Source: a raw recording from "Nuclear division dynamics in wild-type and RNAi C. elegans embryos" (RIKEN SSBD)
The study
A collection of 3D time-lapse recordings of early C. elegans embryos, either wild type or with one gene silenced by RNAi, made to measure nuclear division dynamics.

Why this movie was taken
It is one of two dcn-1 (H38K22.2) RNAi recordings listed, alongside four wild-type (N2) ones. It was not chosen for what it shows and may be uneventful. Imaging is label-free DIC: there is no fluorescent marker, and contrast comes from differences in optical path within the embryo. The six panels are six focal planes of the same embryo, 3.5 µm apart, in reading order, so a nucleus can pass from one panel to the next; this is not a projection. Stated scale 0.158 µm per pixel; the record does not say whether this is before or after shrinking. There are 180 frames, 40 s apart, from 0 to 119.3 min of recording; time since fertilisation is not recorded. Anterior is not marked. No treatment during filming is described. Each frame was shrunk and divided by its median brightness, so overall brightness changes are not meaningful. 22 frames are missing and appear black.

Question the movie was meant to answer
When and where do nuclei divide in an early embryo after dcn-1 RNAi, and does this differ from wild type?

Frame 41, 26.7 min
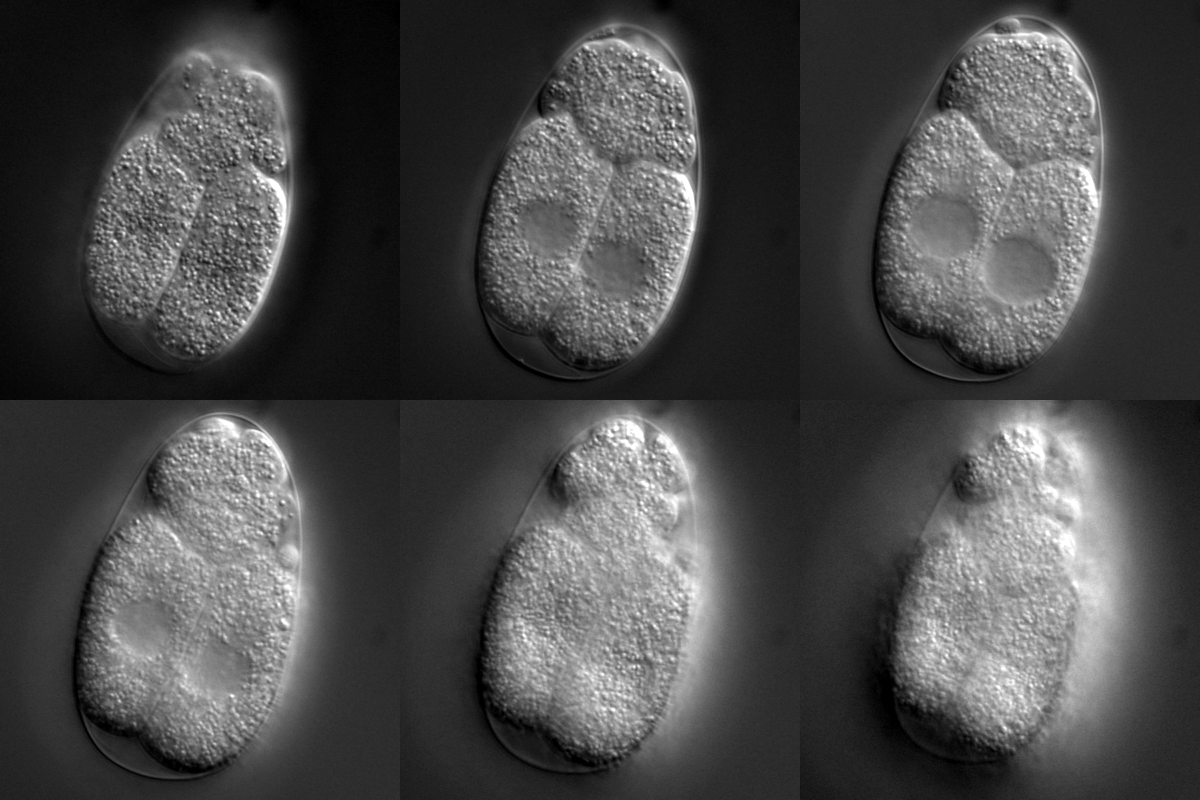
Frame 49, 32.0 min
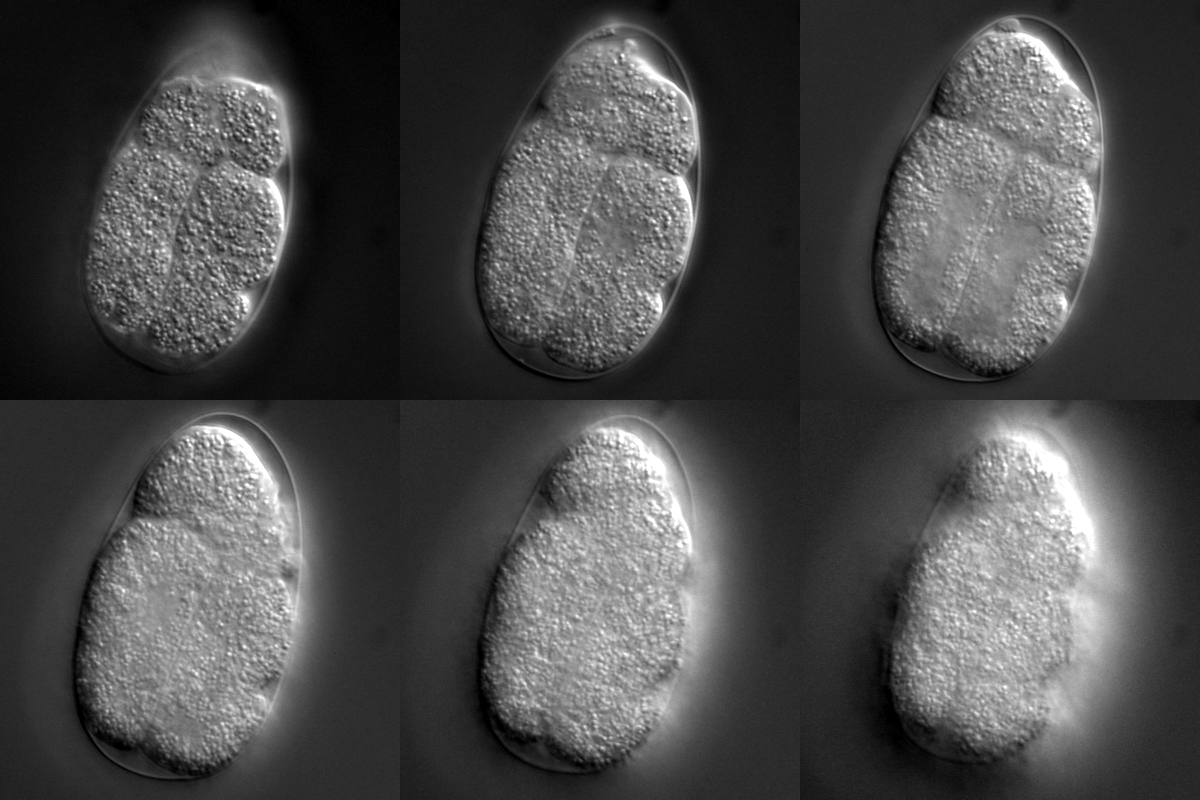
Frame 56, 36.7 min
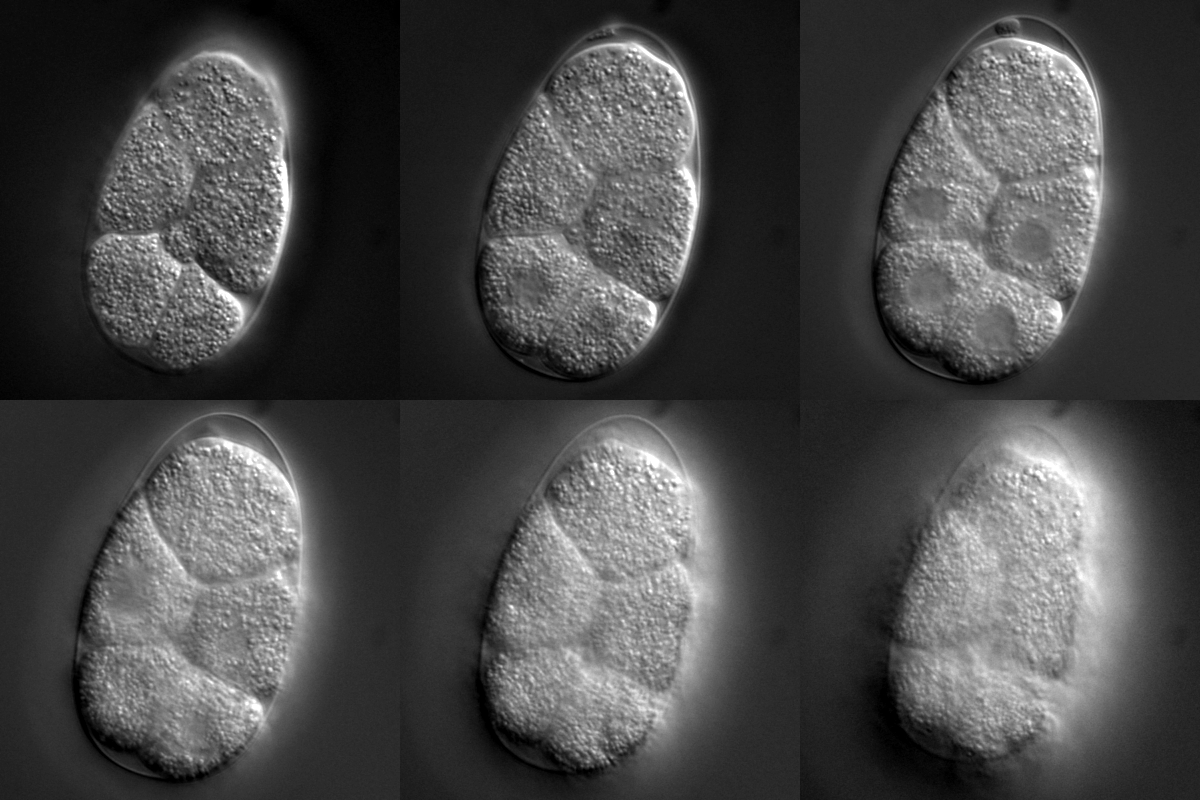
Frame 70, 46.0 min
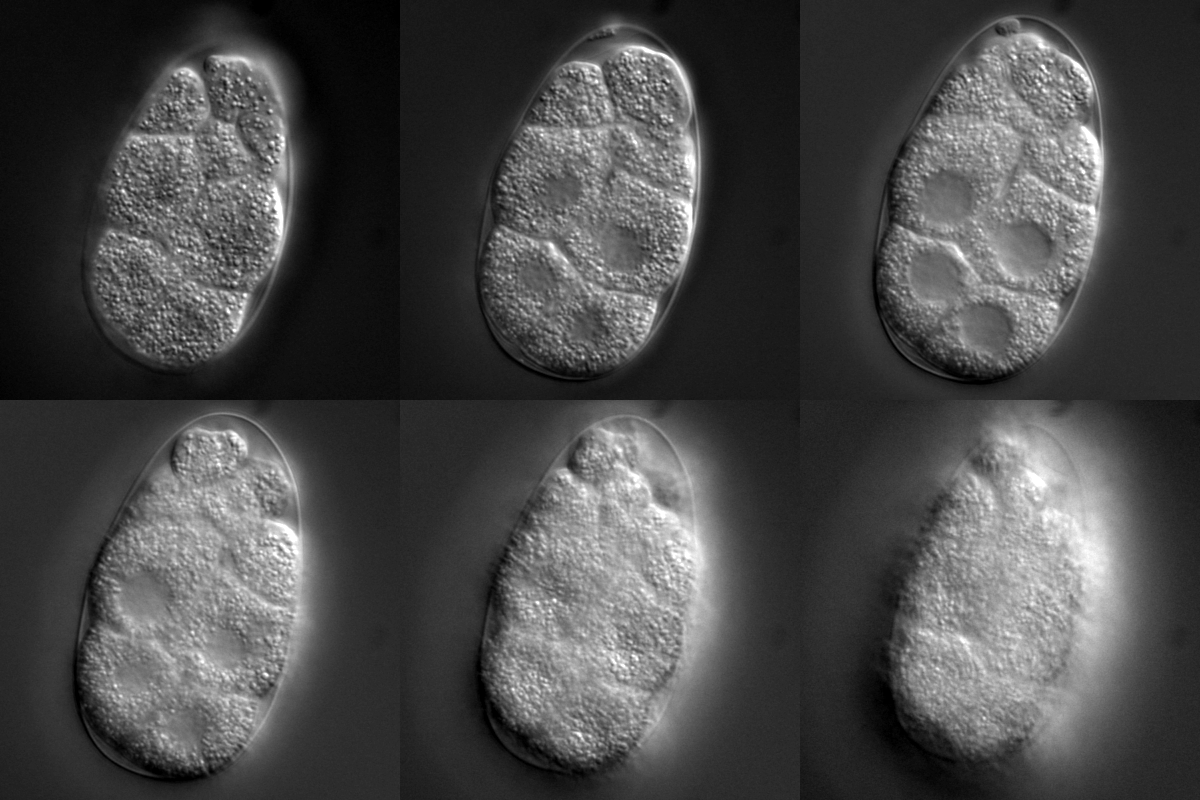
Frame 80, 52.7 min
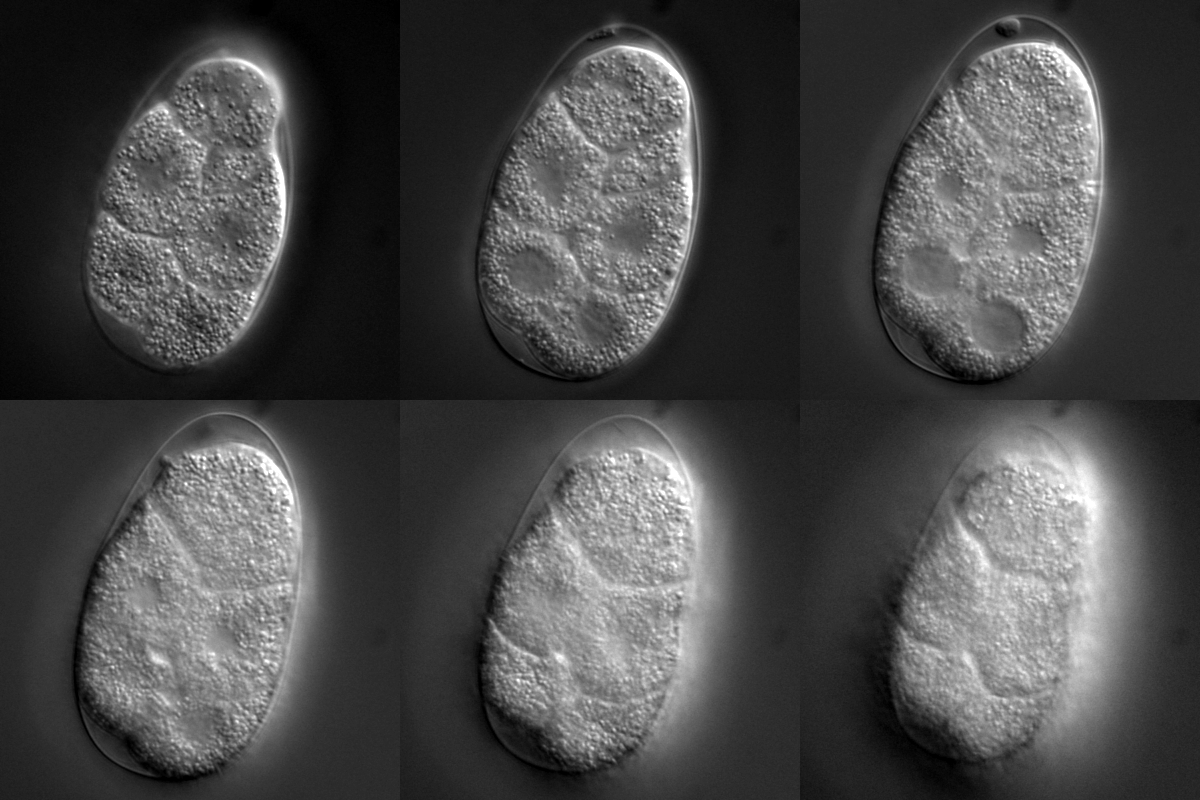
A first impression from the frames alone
The anterior lobe's contraction bouts may follow a free-running clock at near wild-type pace, uncoupled from the delayed nuclei. Frames: bouts of lobing begin at about 25, 38, 54.7 and 72 min and alternate with smooth phases at about 20-23, 34-37, 51-54 and 70 min. Onsets are about 13-17 min apart. Nuclear mitotic entries in the anterior lineage are about 26, 21 and 28 min apart (4, 30-31, 51-52, 80 min). My notes took the drifting phase against mitosis as evidence against a clock. Drift is also what a clock running at a different period from the nuclei would give. The wild-type AB interval in this collection is 14-15 min, so the lobe may keep near-normal time while a nucleus-dependent brake slows the cells. Background knowledge: cortical contraction cycles driven by the cell-cycle oscillator are known in anucleate egg fragments. Inference: this would separate a nuclear (replication or DNA-damage) delay from a slowed cytoplasmic oscillator within one embryo. Caveats: only four onsets, scored by eye; the lobe may have joined the anterior cells by about 54 min; and tip lobes persist after 62 min, which blurs later bouts.

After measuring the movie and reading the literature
A nucleus-free egg fragment contracts in bouts
In one worm embryo, a misplaced first division left a piece with no visible nucleus whose surface went through two clear bouts of bulging and relaxing, one of them while its neighbours were between divisions, but two bouts in one embryo cannot show that it keeps its own clock.

What failed or could not be tested comes first. The claimed 13-17 min clock is not supported statistically: periodograms peak at 15-16.5 min but not above correlated noise (p=0.30-0.46), and log roughness gives no such peak. The fourth bout at 72 min is not separable. No other movie contains a lobe (0 of 5), so nothing here repeats. CDK, myosin, membrane, centrosome and DNA cannot be seen in DIC.

In this dcn-1(RNAi) embryo the pronuclei meet near one end, and the first division makes a furrow along the long axis plus a transverse one, cutting off an anterior lobe. No nucleus is visible in it in six planes at the frames examined, and the visible polar body lies outside. Persistent MEI-1/katanin could displace the spindle, but that is inference; the sister dcn-1 movie divides along the normal axis.

The lobe does alternate between smooth and lobed. Scored in shuffled order, it is lobed at 26-32 min, smooth at 34-37.3, lobed at 38.7-50, smooth at 50.7-52.7, and lobed again from about 54.7 min without becoming smooth again by 70.7. The scoring was not fully blind, since I had seen the frames in order. An automatic contour measure agrees overall (Spearman 0.81), although single planes merge or miss bouts at some thresholds. Around the third onset the lobe's border disappears in the upper plane, so two bouts, not four, belong clearly to a bounded lobe.

Neighbouring nuclear envelopes break down at about 30 and 52 min. The second bout starts between these, in interphase. That onset, one of three, is not explained by neighbours dividing, and is the firmest biological point.

Two gaps, about 12 and 16 min, do not establish a period. The same onsets also fit a slow 27-min cycle with two bouts each, one around mitosis and one in interphase, which would make the lobe as slow as its neighbours. Irregular contractility also remains possible.

Nuclei are slow in this embryo, about 25 min from first to second breakdown against 15-17 min in four wild types, but the other dcn-1 embryo takes about 16-17 min. Slowing is thus seen in one of two dcn-1 embryos, and its cause is untested.

The panels are single focal planes, not projections or averages, and no frames repeat, so processing is unlikely to create the bouts. Missing frames and 3.5 um plane spacing do blur onsets and could hide a small connection or nucleus.

The nearest paper I opened, PMC10627822, shows repeated centrosome duplication in enucleated C. elegans embryos. Cortical bouts in a fragment beside slowed nucleated cells would be new, but older laser-surgery work could not be read.

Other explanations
Probabilities overlap and are judgements. (1) Two bouts per slow cycle (about 30%): the lobe shares a 22-27 min cycle and contracts once around mitosis and once in interphase, as the one-cell embryo does (pseudocleavage, then cytokinesis). For: bouts 1 and 3 start about 27-28 min apart, both near neighbouring NEBD (about -4 and +2.5 min), with bout 2 between. Against: the lobe is contracting at the 30-min NEBD but smooth at the 52-min one. (2) Irregular contractility or blebbing (about 25%). For: unequal intervals, bout 2 lasts 11 min against 6, no significant period. Against: the lobe becomes smooth twice, in all three scored planes. (3) Squeezing by neighbours (about 10%): bout 1 ends as neighbours divide and bout 3 starts around their telophase; against: bout 2. (4) Connection to or fusion with nucleated cells: likely from bout 3 on (border clear in plane 1 at frames 75-78, fading 81-82, gone 83-86; still seen in planes 5-6 to about frame 82). The junction with the right-hand cell also rearranges at frames 20-24, so even early isolation is not proven. (5) Hidden chromatin or a centrosome: not excluded by DIC. (6) Segmentation or display artefact: unlikely for bouts 1-2, which are plain in single frames. Why the nuclei are slow (replication or DNA-damage brake, posterior-type cytoplasm, spindle damage) is untested.

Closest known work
Nearest opened: PMC10627822 (keyword passages). Genetically enucleated C. elegans embryos; centrosomes duplicate periodically, which 'appeared to correspond to the cell cycle', and cytokinesis is impaired. Same: cycling without a nucleus in this species. Differs: whole embryo with centrosomes, centrosome read-out, no nucleated neighbours. Left as new, if real: cortical bouts in an apparently nucleus-free fragment beside slowed nucleated cells. 
PMC5636809 (keyword passages; abstract): starfish oocyte contraction waves follow cdk1 removal; a meiotic wave in another animal. PMC5068946 (keyword passages; abstract): CUL-3/MEL-26 removal of MEI-1; gives a likely route to a displaced spindle; the passages returned say nothing on lobes. Not opened, abstracts or openings only: PMC5354522 (RhoA pacemaker of myosin foci in the zygote), PMC5058509 (replication-stress delay in early embryos). From memory, unverified: contraction cycles in anucleate frog egg fragments, and 1980s Schierenberg and Wood laser work on C. elegans cycle timing; checks returned neither, so the result may already be in print.

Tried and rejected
Two contour detectors followed the eggshell and were dropped; the third, limited to inside a fixed shell outline, follows most of the margin but is noisy at the left edge and at clear blebs. Frame differences did not isolate bouts, because cell movements and missing frames enter. Periodicity tests came out non-significant. Roughness was not measured on wild-type cortex or on the second dcn-1 embryo, so how often ordinary cells show such bouts is unknown. The reader's wild-type interval (14-15 min) was re-read by eye as 15-17.

